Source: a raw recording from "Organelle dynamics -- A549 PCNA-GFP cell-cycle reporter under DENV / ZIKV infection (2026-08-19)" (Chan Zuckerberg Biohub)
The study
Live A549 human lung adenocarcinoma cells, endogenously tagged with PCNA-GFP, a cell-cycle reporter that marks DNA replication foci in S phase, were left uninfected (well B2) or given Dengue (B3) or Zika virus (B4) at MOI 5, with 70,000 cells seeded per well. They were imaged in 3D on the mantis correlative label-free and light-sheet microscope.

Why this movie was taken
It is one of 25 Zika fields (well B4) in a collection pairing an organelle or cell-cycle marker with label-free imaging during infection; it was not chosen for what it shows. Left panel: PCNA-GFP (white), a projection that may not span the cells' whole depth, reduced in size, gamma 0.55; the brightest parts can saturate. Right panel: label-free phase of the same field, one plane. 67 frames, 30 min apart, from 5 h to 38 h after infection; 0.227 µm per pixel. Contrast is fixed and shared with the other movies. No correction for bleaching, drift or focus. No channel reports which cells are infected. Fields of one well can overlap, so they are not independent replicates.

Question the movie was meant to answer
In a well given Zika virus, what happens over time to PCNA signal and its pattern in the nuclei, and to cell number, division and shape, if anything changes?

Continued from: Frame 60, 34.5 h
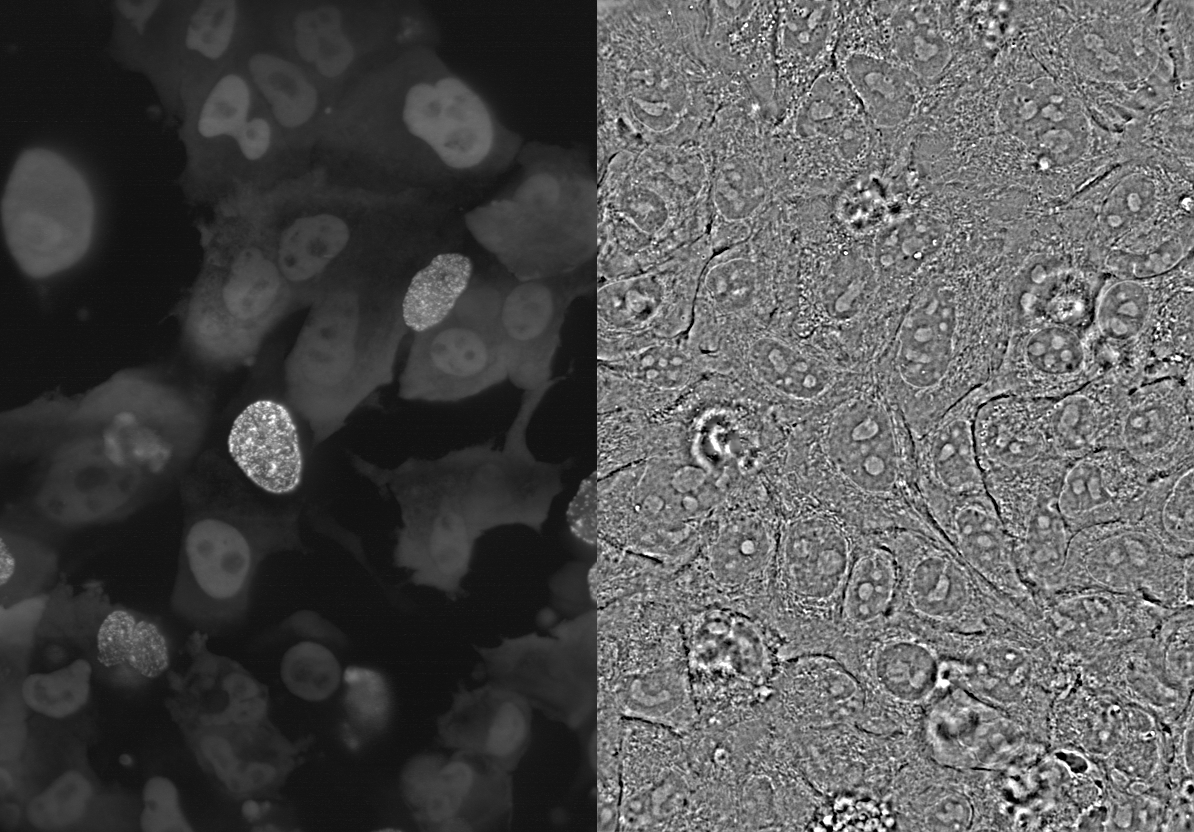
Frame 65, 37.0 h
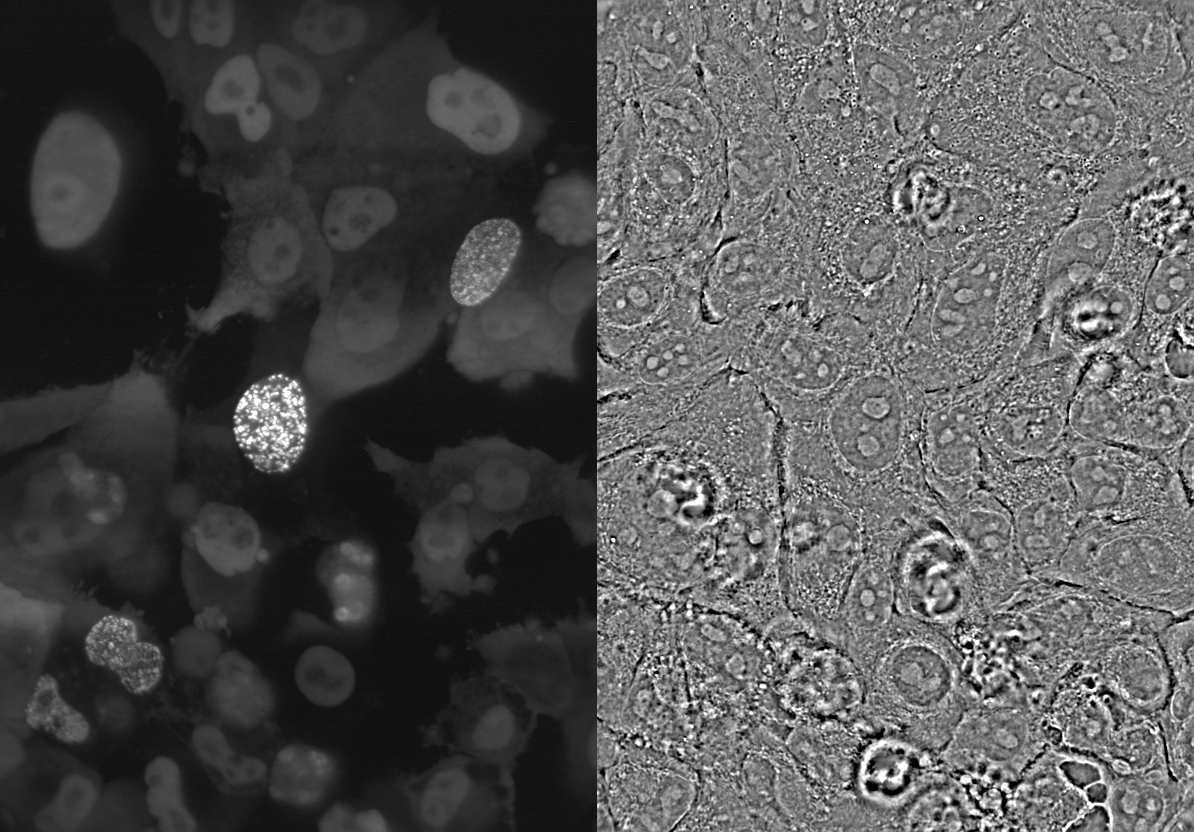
Replication still advances and starts at 37.0 h, but two more living cells probably die. The central nucleus moves toward late S: by 37.0 h its PCNA has gathered into bright, separate clusters as later domains replicate. The folded nucleus near the lower-left edge goes from smooth to focal by 35.0 h, so its deformed shape did not prevent S entry. Its notched neighbour keeps replicating. The upper-right oval still has fine foci about 9 h after entering S, which is not unusual here: nuclei followed earlier took about 11–16 h to complete S.

At the right edge, a spread cell without foci collapses between 35.5 and 36.0 h into a granular, blebbed mass that persists. A lower cell without clear PCNA-GFP turns granular in the same half hour, its nucleus and nucleoli lost from view. Both fit apoptosis, and the first shows it is not limited to S phase. The smooth nucleus below the central one turns angular at 37.0 h with small bodies around it, either early damage or overlying debris.

No clear mitosis is visible. More dead-cell material accumulates, but infection is unmarked, so Zika cannot be named the cause.

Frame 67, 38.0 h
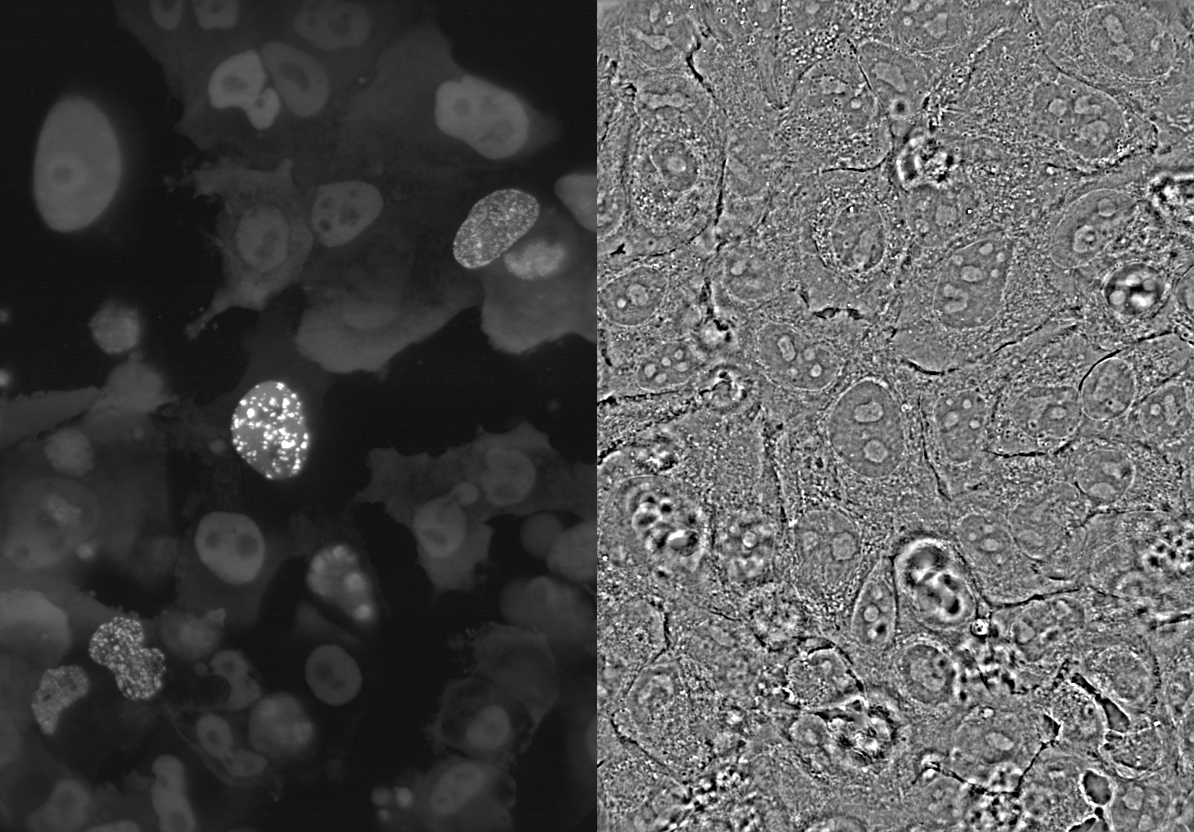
The central nucleus is close to finishing S phase: between 37.0 and 38.0 h its dense PCNA clusters thin into fewer, well-separated large ones while the diffuse pool between them rises, as expected when clamps come off completed domains and only the latest-replicating DNA remains. It has not reached G2. The upper-right oval and the two misshapen lower-left nuclei keep finer foci, so they are still replicating.

The smooth nucleus below the central one is rounded again with two clear nucleoli, so the angular outline at 37.0 h was not early death; overlying debris or passing deformation fits better. A bright, irregular PCNA body appears beside the upper-right oval, near a refractile body in phase. It is probably dead-cell material, since the cell beneath stays spread, but a condensing nucleus is not excluded.

No mitosis is clear. Over the movie, replication and division persisted for most of the time, then S-phase nuclei became fewer as deaths and debris accumulated. Uninfected fields also lose S-phase nuclei late, but gather little granular dead-cell material, so the late death is the better candidate for a Zika effect; without an infection marker it stays unproven.

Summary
PCNA-GFP follows the replication clamp: smooth in G1 and G2 nuclei, focal while DNA replicates in S, and spread through the cell once the envelope opens at mitosis. From 5 h, A549 cells cycled asynchronously. Smooth nuclei abruptly filled with foci as they entered S (8.0, 14.0–15.0, 24.0 h). Foci later coarsened and merged, then disappeared, often within one or two frames, as the last clamps were unloaded (17.0, 21.0, 30.0 h). Followed nuclei took about 11–16 h to complete S and 1–3 h to pass G2; HeLa cells in other work take about 7 h and 2 h (PMC3447815). Divisions continued (6.0, 9.0, 12.0, 17.0, 18.5, 23.5, 29.0, 31.0 h), with probable mitoses at 32.0 h. Daughters regained nuclear PCNA over roughly 2–4 h. A cell probably died at 10.0 h, two focal nuclei broke up by 25.0 and 27.0 h, and two more cells collapsed by 36.0 h, all consistent with apoptosis. At 38.0 h one cell was finishing S, three others were replicating, and much of the layer remained.

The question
Partly answered. PCNA kept its normal sequence of smooth, focal, smooth and dispersed, so no complete cell-cycle block is visible. Replicating nuclei become fewer: an automated count falls from 14–18 at 11–21 h to about 4 at 37 h, and no clear division follows the mitoses at 32.0 h. The same count also falls late in three uninfected fields (peaks of 17, 11 and 8, down to about 7, 3 and 5), as expected if crowding slows cycling, so this fall need not be due to Zika. Some automatically tracked S phases in uninfected fields are similarly long. Dead-cell material does differ: granular material covers about 7–11% of the phase image late (32–38 h) in three Zika fields, against 0–2% in three uninfected fields. This supports late death linked to the Zika well, but there is one well per condition, fields may overlap, drifting debris is included and infected cells are unmarked. Cell number cannot be stated reliably: movement across the edges, overlap and unlabelled cells interfere.

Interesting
1. Two cells died while carrying S-phase foci, and others died without foci. This could reflect infection, replication stress or innate signalling; A549 cells resist Zika-induced apoptosis unless RIG-I sensing is lost (PMC7349056). Confidence is high for collapse, low for cause in any one cell. Test with viral-antigen, γH2AX and caspase-3 staining, against uninfected wells.

2. Folded nuclei entered S (27.0, 35.0 h), and a bent one straightened while replicating (29.5–34.5 h). Folding therefore need not stop replication. Confidence is high for this; the cause is unknown. Stain lamin, ER and viral dsRNA, and compare matched cell densities.

3. A G2 cell dispersed its PCNA at 30.0 h, blebbed and respread with a single large nucleus and no visible sister, so it probably left mitosis without dividing. Confidence is moderate, since an overlapped daughter could be missed. Test with a DNA label and frames every few minutes.

4. A round cell on the left kept a compact, PCNA-rich nucleus from 9.0 to 38.0 h. It is not the large nucleus that divided at 16.5–17.0 h, and its PCNA never visibly dispersed, so it is not a failed mitosis. A thick, loosely attached or engulfed cell is possible. Full-depth imaging with a membrane label would decide.

